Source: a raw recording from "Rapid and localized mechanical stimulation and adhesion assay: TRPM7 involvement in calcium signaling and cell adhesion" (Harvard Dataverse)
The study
The authors vibrate the gel beside human umbilical vein endothelial cells (HUVECs) with a glass probe and follow intracellular calcium. One series varies the gel coating; the other compares siRNA against the ion channel TRPM7 with non-targeting siRNA.

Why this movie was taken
It is one of many single-field recordings in the siRNA series, not selected for what it shows. Cells received TRPM7 siRNA 2 days earlier and sit on fibronectin-coated 20 kPa polyacrylamide at 37 C. Left: DIC. Right: same field, YPet/ECFP ratio of the Cameleon FRET sensor (higher = more calcium), log colour scale: blue <=1.5, cyan 2.0, green 2.7, yellow 3.7, red >=5. Brightness follows sensor fluorescence; colour in dim areas is unreliable. 40x widefield, pixel about 0.4 µm (inferred). 25 frames over 572 s, unevenly spaced: 30 s apart to 120 s, a pause, about 5-10 s apart from 196 to 272 s, then 30 s again. One stimulus (about 207 Hz, probe 6 µm from the cell edge per the paper) falls in the pause between frames 5 and 6 (120-196 s); the vibration is not filmed and the probe position is not logged. Smoothed, background-subtracted; no bleach or drift correction.

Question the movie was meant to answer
Does the calcium ratio in a TRPM7 siRNA-treated cell change after local vibration of the gel, and if so where, when and for how long?

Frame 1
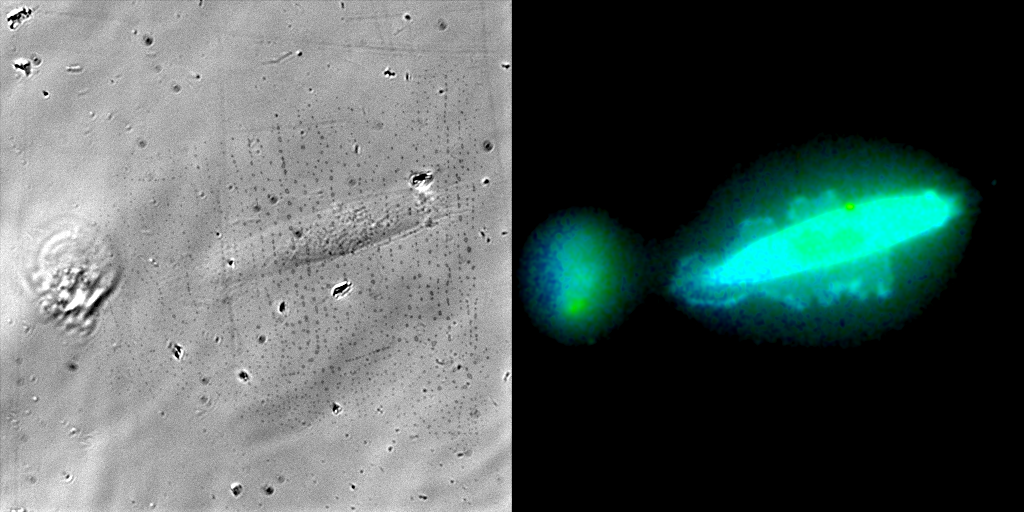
A human endothelial cell lies stretched on a soft fibronectin-coated gel. Its spindle-shaped body is roughly 100 µm long, and dim sensor signal also outlines thin, lobed margins along both flanks, probably lamellae, reaching about 20-24 µm from the cell's long axis. Integrins bind the fibronectin and link it to actin, so the cell can feel deformation of the gel. Endothelial cells normally keep cytosolic calcium low by pumping it out or into the endoplasmic reticulum, and raise it by opening plasma-membrane channels or releasing the store. TRPM7, a channel that passes calcium and magnesium and is fused to a kinase, is a candidate for turning mechanical force into calcium entry. Two days of siRNA should have reduced it, though nothing here measures how far. The coming vibration asks whether calcium still rises without its full contribution.

For now the spread cell appears to be at rest: its Cameleon ratio is 2.0-2.1 and fairly even from end to end, apart from one tiny spot on a flank that reads near 3. Two adjoining rounded regions in the middle, probably a lobed or double nucleus, read about 6% higher, which may reflect the sensor's surroundings there rather than more calcium. The neighbour is rounded and coarsely granular, so it is poorly spread and perhaps unhealthy or detaching; its weak, uneven sensor signal makes its calcium hard to judge. One frame cannot show whether either baseline is steady.

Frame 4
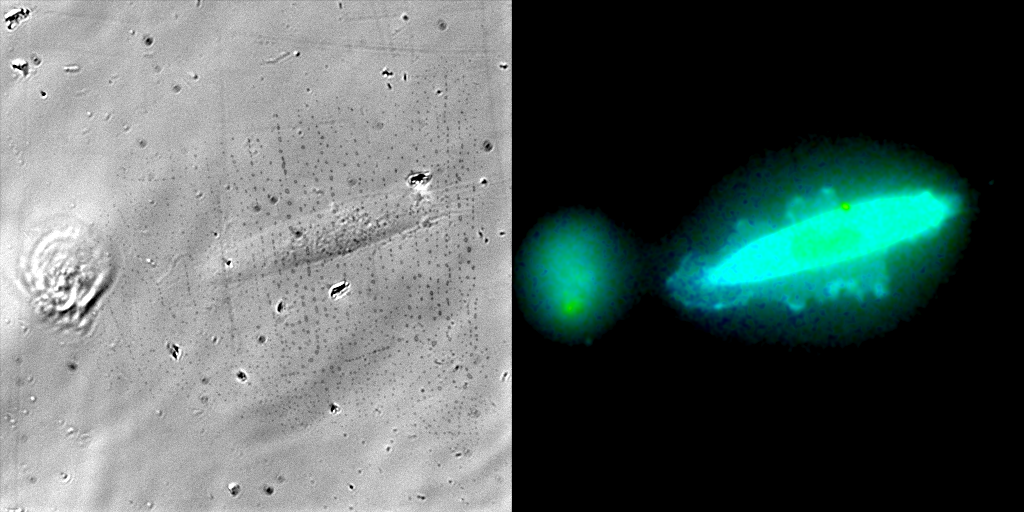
The spread cell holds its calcium steady before the vibration: the Cameleon ratio stays at 2.0-2.1 along its length in all four frames, which span 90 s, and the whole-cell average varies by less than 1%. Calcium leak and removal therefore appear balanced, giving a usable baseline, though brief transients between frames would be missed. The slightly higher nuclear regions persist, favouring a fixed sensor property over a calcium signal. So does the tiny high-ratio spot on the cell's flank, which is too constant for a calcium puff and may be a sensor aggregate or a vesicle.

The thin flank margins change slowly: one small lobe on the spot-bearing flank fades, and the broader margin opposite draws in by about 1 µm, probably through local actin turnover.

The rounded neighbour is more active: its coarse surface folds and granules rearrange, probably by actomyosin contraction or blebbing, and it slips 1-2 µm away from the spread cell, as a loosely attached cell might. Its ratio evens out, but weak signal and motion make that poor evidence of a calcium change.

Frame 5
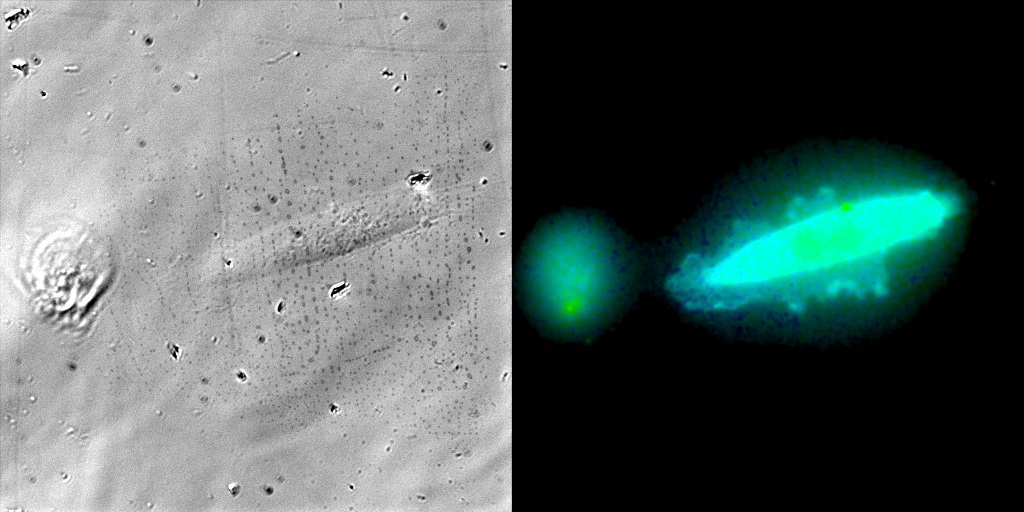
The spread cell reaches the stimulus with its calcium at rest. This fifth frame falls at 120 s and is the last before the vibration. Its Cameleon ratio stays at 2.0-2.1 from tip to tip, within about 1% of the earlier frames, and the nuclear regions keep the same small excess over the cytoplasm around them. The tiny flank spot remains fixed. Any clear jump after the pause can therefore be judged against five quiet frames, although this baseline says nothing about how much TRPM7 remains.

The thin margins keep remodelling slightly: the broader flank margin continues to creep toward the body, about 1-1.5 µm in all since the start, while the lamella at the tip facing the neighbour becomes more ruffled, probably through local actin turnover. The body stays put, so this happens without a visible cell-wide calcium signal.

The rounded neighbour has stopped slipping, and its off-centre higher-ratio spot persists, which argues against a brief transient there.

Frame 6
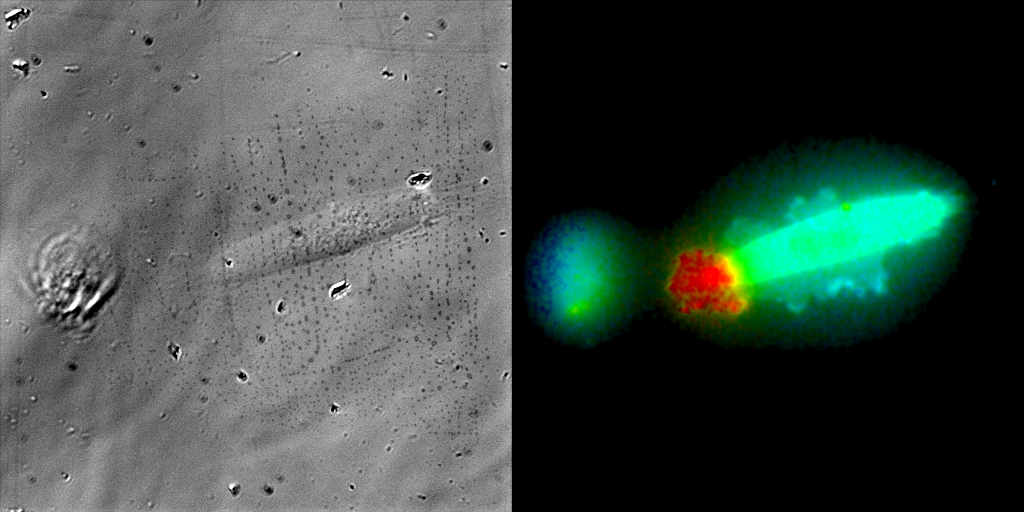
The vibration has now been delivered, and the spread cell shows a very strong, local calcium signal: this sixth frame is the first after the pause, at about 196 s despite its label. The lamella facing the neighbour and the adjoining tip jump from a ratio near 2 to at least 5. The signal falls steeply where the tip joins the body, while the nucleus and far end stay near baseline. Such a gradient suggests calcium entering or being released at the tip, with buffers and pumps limiting its spread. Mechanically gated channels are likely candidates, including leftover TRPM7, but store release or a small membrane tear could also contribute. Sensor signal in the lamella is dim, so the exact ratio is uncertain, yet the gradient reaches the brighter tip.

The tip probably lay nearest the probe. The spindle has not visibly retracted. The rounded neighbour has shifted slightly toward it, consistent with loose attachment, and its uneven ratio change is too weak to interpret.

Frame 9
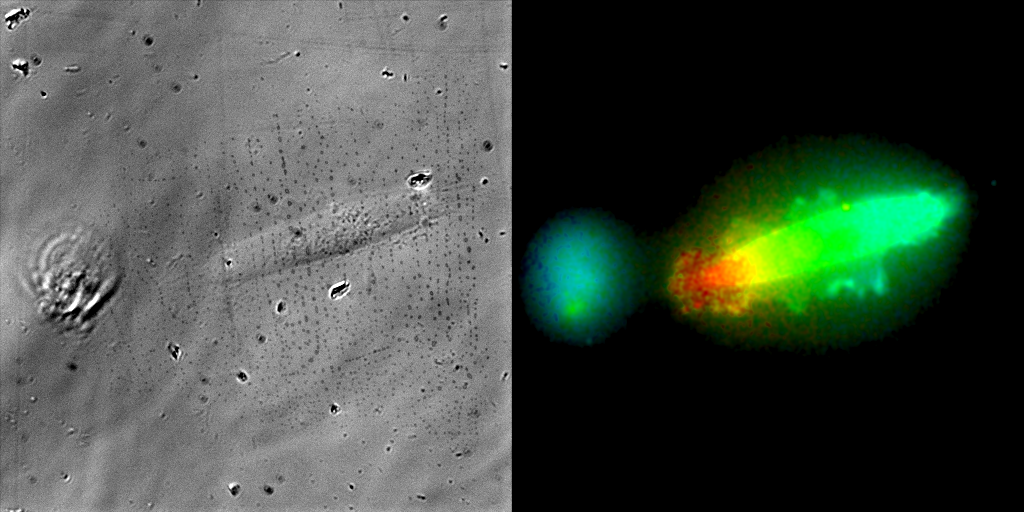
The spread cell's calcium is now moving out of the stimulated tip and into the body, while the tip starts to recover. Over the 18 s from 196 to 214 s the high-ratio zone first extends toward the body while the tip stays near or above 5. The tip then falls to about 4.3-4.5, as the region around the nucleus climbs to about 2.6-3 and the far end rises only slightly, to about 2.3.

The once-steep edge has become a smooth ramp that weakens with distance, and its advance slows from about 2.5 to 1 µm/s. Diffusion slows in this way, whereas a regenerative store-release wave tends to keep its speed and height; waves crossing chains of endothelial cells average about 17 µm/s (PMC3531288). Buffered diffusion from the tip is therefore the likelier explanation, with some store release still possible. Yet the whole-cell average climbs from about 17% to 38% above rest, so the falling tip does not prove that the supply has stopped. Either calcium is still being added by entry or release, or the tip, beyond the top of the ratio scale, held more than the ratio could show. A small membrane tear that reseals would fit as well as a channel.

The cell's outline holds, with no visible retraction. The dim neighbour shows no clear rise.

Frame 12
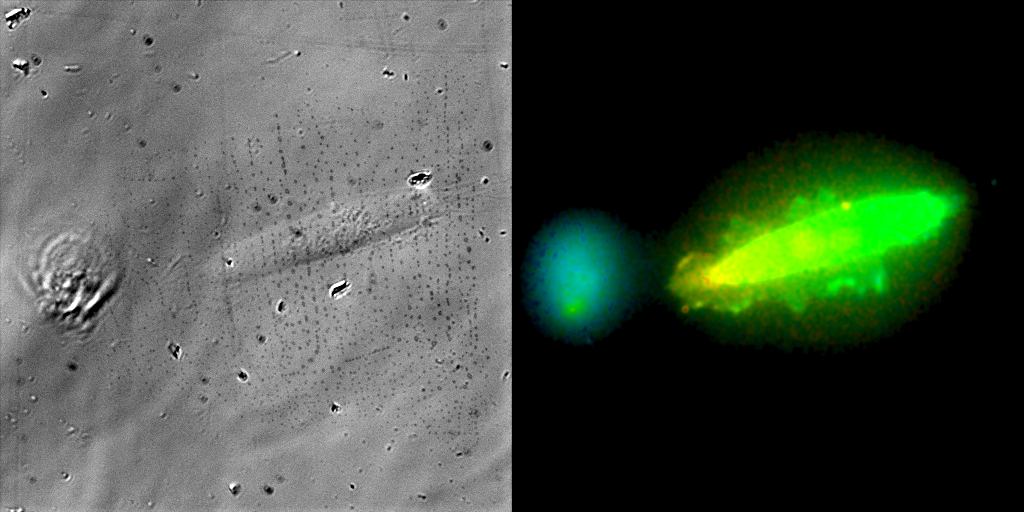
The spread cell is sharing its calcium out along its length: the tip keeps falling while the far end rises, leaving the whole cell above baseline. These three frames run from 222 to 242 s. The lamella drops steadily, from about 4.4 at 214 s to about 3.5, the nuclear region climbs to about 3.1-3.4, and the far end rises from about 2.3 to 2.7. The whole-cell average edges up only from about 38% to 43% above rest, so most of the change is now redistribution.

Opposite changes at the two ends favour diffusion down the gradient, and no crest travels along the cell, arguing against a regenerative wave. The spread needs an effective diffusion of roughly 30 µm²/s, provided the tip began with more calcium than the capped ratio shows. That is plausible for calcium carried on mobile proteins: calmodulin alone diffuses at 20-30 µm²/s (PMC11550887). IP3-driven release or weak entry elsewhere could help, but is not required.

The lamella's edge resolves into a curved ruffle, but the body has not retracted. The neighbour's ratio stays flat, so no signal visibly passes to it, although its poor condition weakens that test.

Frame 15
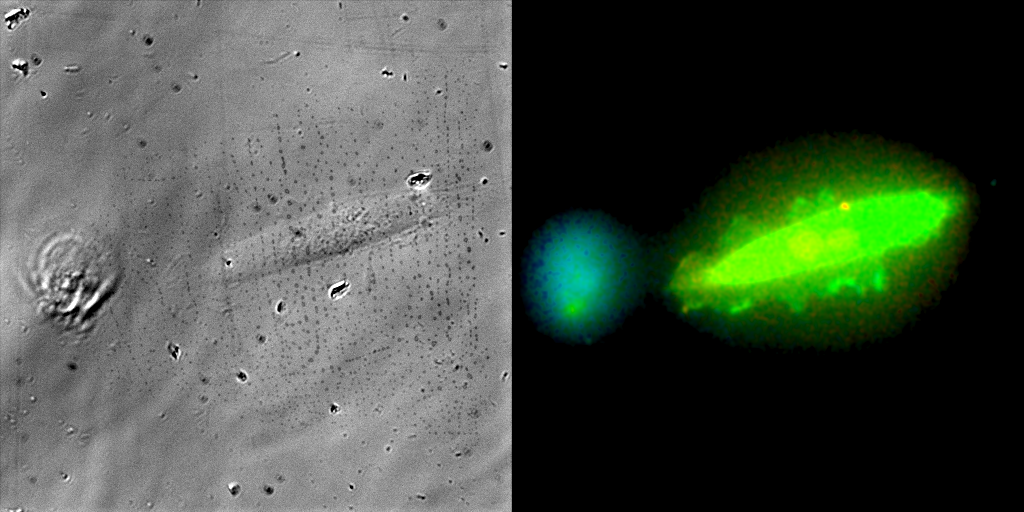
The spread cell's calcium is evening out from end to end, while its total has reached a plateau rather than begun to fall. These frames run from 252 to 272 s, the end of the close sampling. From 242 s the tip falls from about 3.5 to 3.2, the nuclear regions hold steady, and the far end climbs from about 2.7 to 2.9, so the gradient is nearly gone. The whole-cell average stays about 43% above rest throughout. Mixing is therefore outpacing net removal. Slow pumping, calcium coming off buffers, or continued weak entry, perhaps store-operated, could each hold the plateau.

As the cytoplasm levels, the paired nuclear regions stand out again. Their excess over the cytoplasm beside them is about 6-9%, much as at rest, which favours the old sensor offset; calcium inside the nucleus simply follows the cytoplasm. The tiny flank spot has climbed too, from about 2.9 at rest to nearly 3.9, so it holds sensor that still responds to calcium.

The spindle body keeps its outline, and the rounded neighbour's ratio still shows no rise.

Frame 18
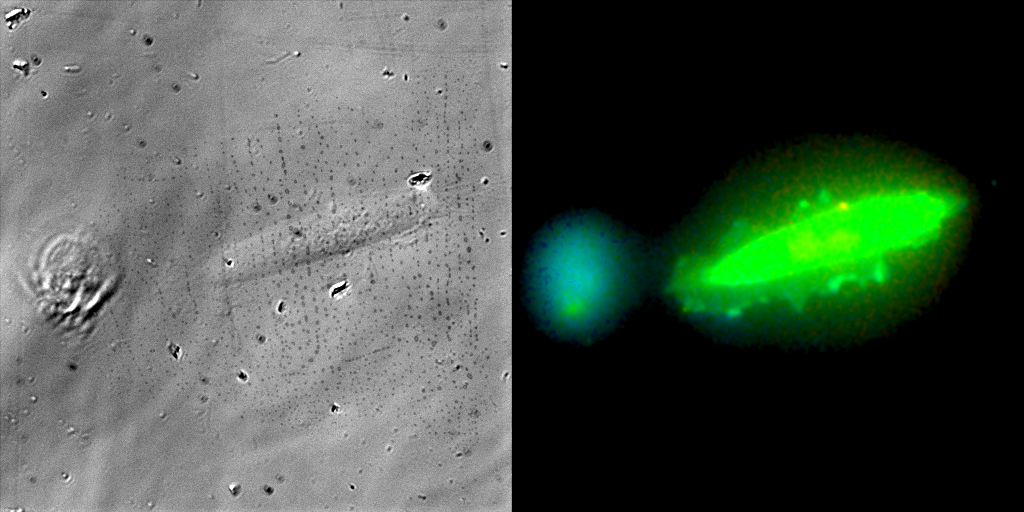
The spread cell has begun to clear calcium as a whole, rather than just redistribute it. These three frames run from 302 to 362 s. The tip falls from about 3.2 to 2.7, the body follows, and the far end holds near 2.9 at 302 s before slipping to about 2.75. The whole-cell average drops from about 43% to 31% above rest. With no region gaining, mixing cannot explain the loss, so removal by plasma-membrane pumps or exchangers and by SERCA into the store now exceeds entry. Any store-operated entry must be too weak to hold the plateau, but the cell remains well above rest nearly three minutes after the first post-stimulus frame.

The stimulated lamella and the flank lobes fall to about 2.7, in step with the body, so clearance is not yet visibly faster in the thin margins. The paired nuclear regions fall too and keep about the same 5-6% excess as before the stimulus, consistent with an offset rather than slower nuclear clearance.

The spindle body holds its outline, but its thin margins are drawing in. The broader flank margin now reaches just under 20 µm from the long axis, and the opposite lobes have begun to follow. The neighbour still shows no rise.

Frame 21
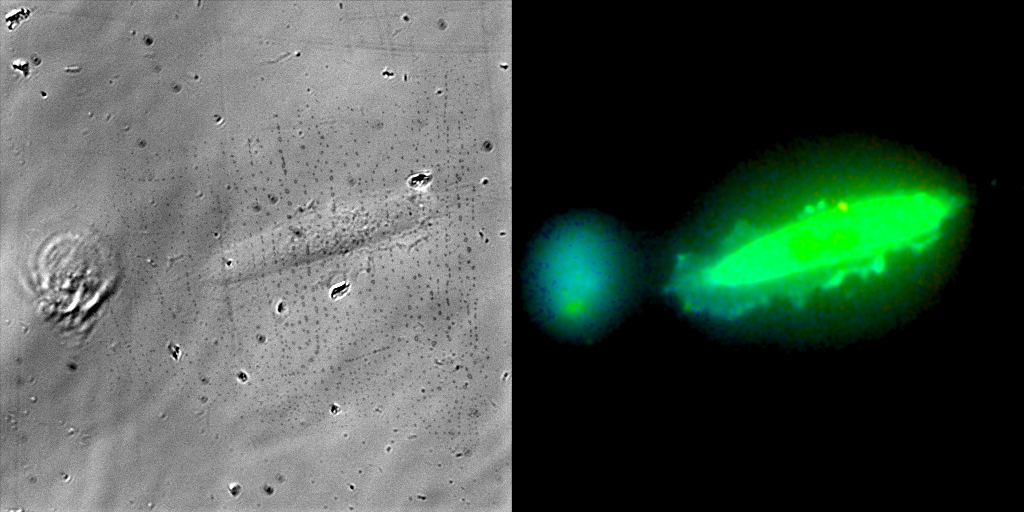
The spread cell keeps clearing calcium, and the end that was stimulated is now recovering slightly ahead. These frames run from 392 to 452 s. The ratio at that tip falls from about 2.7 to 2.4 and its lamella to about 2.3, while the far end eases from about 2.75 to 2.55. Half of that difference was already there at rest, when the tip read 2.0 and the far end 2.1. Allowing for it, the tip is about 18% above its own rest and the far end about 21-22%. This small reversal is something diffusion alone could not produce, so net removal may be stronger, or remaining entry weaker, near the stimulated end. Thin lamella gives pumps much membrane per volume, and plasma-membrane pumps there may still be calmodulin-activated, though both are guesses. Uniform photobleaching would not readily explain the reversal.

The paired nuclear regions fall alongside the cytoplasm and keep the same small excess, again favouring a sensor offset. The thin flank margins are retracting: lobes on both sides move toward the body by 1-4 µm in these 90 s and their edges thicken into ruffles, probably through actomyosin pulling or lost protrusion, while the body keeps its outline. The whole cell remains about 20% above rest over four minutes after the first post-stimulus frame; the neighbour stays flat.

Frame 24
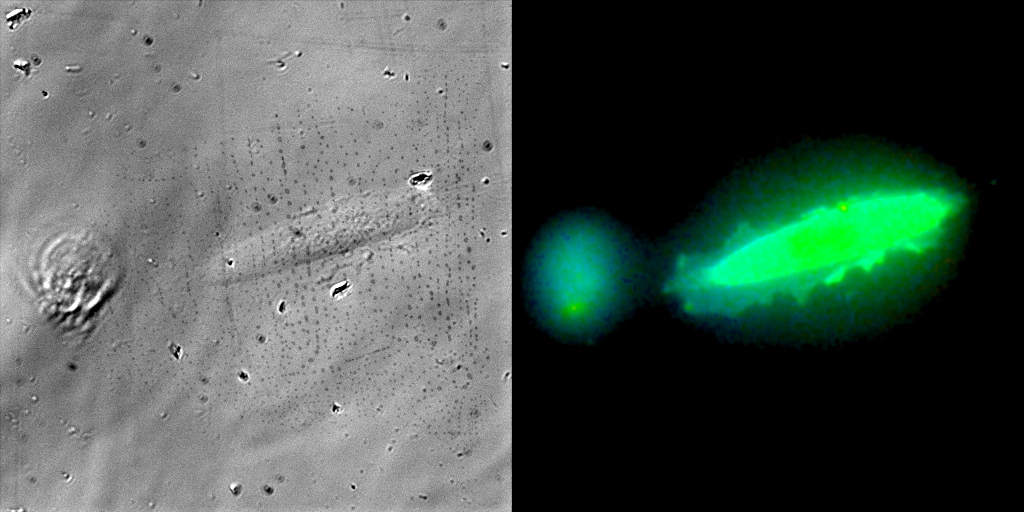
The spread cell keeps lowering its calcium, but more slowly, as expected when removal pumps have less excess to work on. These frames run from 482 to 542 s. The stimulated tip slips from about 2.4 to 2.3 and the far end from about 2.55 to 2.45; measured against each region's own resting ratio, the tip is 12% and the far end 16-17% high, so the slight reversed gradient persists. Since about 302 s the excess has shrunk roughly in proportion to what remains, with a time constant of about four to five minutes. Simple recovery toward rest therefore suffices, and no residual leak is needed to explain why the body is still above 2 nearly six minutes after the first post-stimulus frame. Drift or bleaching could also shift so small a difference.

The nuclear regions keep their small excess, in keeping with an offset. The flank spot's ratio falls with the cell around it, as responsive sensor would.

The thin margins go on retracting. The lobes on the spot-bearing flank collapse onto the body edge, and the broader margin opposite draws in to about 16 µm from the long axis, its edge thickening into ruffles, while a smaller lobe pushes outward near the far end. Actomyosin contraction or loss of adhesion probably drives the retraction. The body keeps its outline, and the neighbour stays flat.

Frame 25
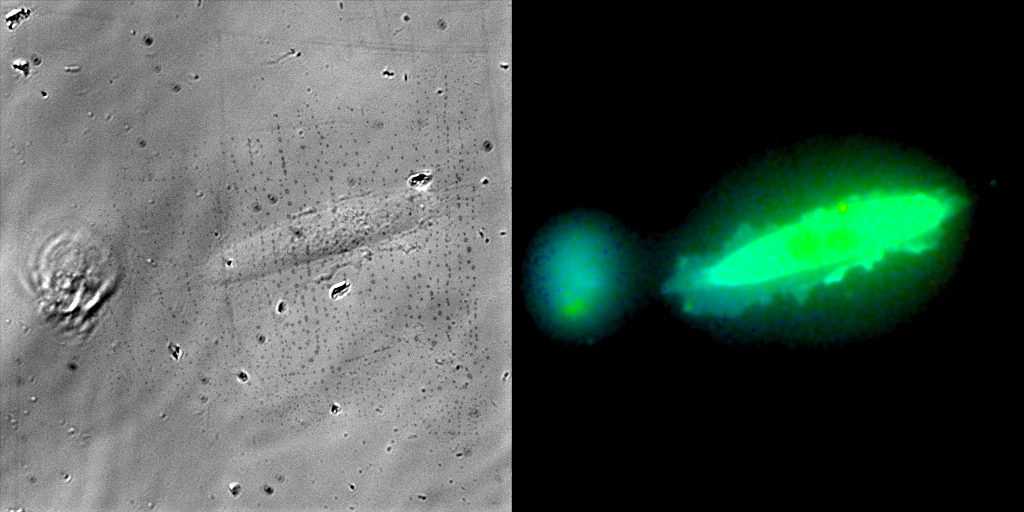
The spread cell is still clearing calcium, slowly, and the recording ends before it clearly reaches rest. Over this last 30 s the Cameleon ratio in the cytoplasm eases slightly, to roughly 2.2 at the stimulated tip and its lamella and 2.4 toward the far end, about 10-14% above each region's resting value. The two rounded nuclear regions fall with the cytoplasm and keep the small excess they had before the stimulus, which fits a sensor offset and gives no sign of slower nuclear clearance. The remaining excess fits an unfinished recovery; residual leak or entry, or uncorrected drift, could also contribute.

The spindle body keeps its outline, but the broader flank margin has drawn in to about 15 µm from the long axis, from nearly 24 µm at the start, with ruffled edges. The neighbour's folds and ratio barely change.

So this TRPM7 siRNA-treated cell did respond: calcium rose strongly at one tip, spread through the body within about a minute of the first post-stimulus frame, and was still declining more than six minutes after it. Full TRPM7 expression may therefore not be essential, but the knockdown is unmeasured here, and one cell cannot show whether the response was weakened or which channel opened.

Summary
This endothelial cell grips the gel through integrins, so local vibration can strain its membrane and cytoskeleton. Calcium probably enters or is released where strain is greatest, spreads through buffered cytoplasm, and is removed by pumps and exchangers. The spread cell's Cameleon ratio stayed at 2.0-2.1 from 0 to 120 s, varying by about 1%. At 196 s, the first frame after the vibration, the tip and lamella facing the neighbour read 5 or more, while the nucleus and far end remained near rest. By 242 s the tip had fallen to about 3.5 and the far end had risen to about 2.7, and the whole-cell average had climbed from 17% to 43% above rest. The gradient had nearly gone by 272 s, at about 3.2 against 2.9, and the whole cell then declined as removal exceeded entry, with a time constant of roughly four to five minutes. At 572 s it remained about 13% above rest, near 2.2-2.4. The spindle body kept its outline while its thin flank margins retracted, and the rounded neighbour showed no clear rise.

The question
Yes: calcium rose in this siRNA-treated cell. The rise is clear against frames 1-5. Frame 6 (196 s; labelled 119 s) shows it confined to one tip, frames 7-15 show it spreading, and frames 16-25 show decline. It lasted more than six minutes after that first post-stimulus frame, with the end not captured. The movie answers where clearly, but when and how long only partly: onset and perhaps the peak fell in the unfilmed pause, the ratio exceeds the scale, and drift could account for part of the small late excess. Probe position is unlogged, so the link to vibration is strong by timing but not by location. Cells vary widely: among other recordings in the series, a TRPM7 siRNA cell from the same dish showed no rise in the first minute after the stimulus, two more rose by about 8-14% on average, and two non-targeting cells by about 10-20%. TRPM7's contribution therefore cannot be read from this cell, and its knockdown is unmeasured.

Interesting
1. The tip that rose first ended slightly lower than the far end (452-542 s). About half the difference was present at rest; the remaining reversal, about 4%, exceeds the baseline scatter but is small. Pumps may be more effective there, through thin lamella or lasting calmodulin activation. Partially inhibiting plasma-membrane pumps, or stimulating a thicker region, would test this.

2. Calcium crossed roughly 100 µm within about a minute, its front slowing from about 2.5 to 1 µm/s and its amplitude falling with distance. Diffusion at about 30 µm²/s from an off-scale tip reproduces most of this, so I am fairly confident there was no full regenerative wave. The rising whole-cell average still allows continued entry or store release after 196 s. Store depletion with thapsigargin, IP3-receptor block, calcium-free medium and a lower-affinity sensor would separate these.

3. The broader flank margin retracted from about 24 to 15 µm from the long axis. It was already creeping inward before the stimulus, at about 0.6 µm/min, and moved at about 1.2 µm/min after 300 s, when the opposite lobes also collapsed onto the body. Raised calcium might promote this through myosin contraction, but the earlier movement keeps confidence low. Imaging unstimulated, BAPTA-loaded and blebbistatin-treated cells would test it.

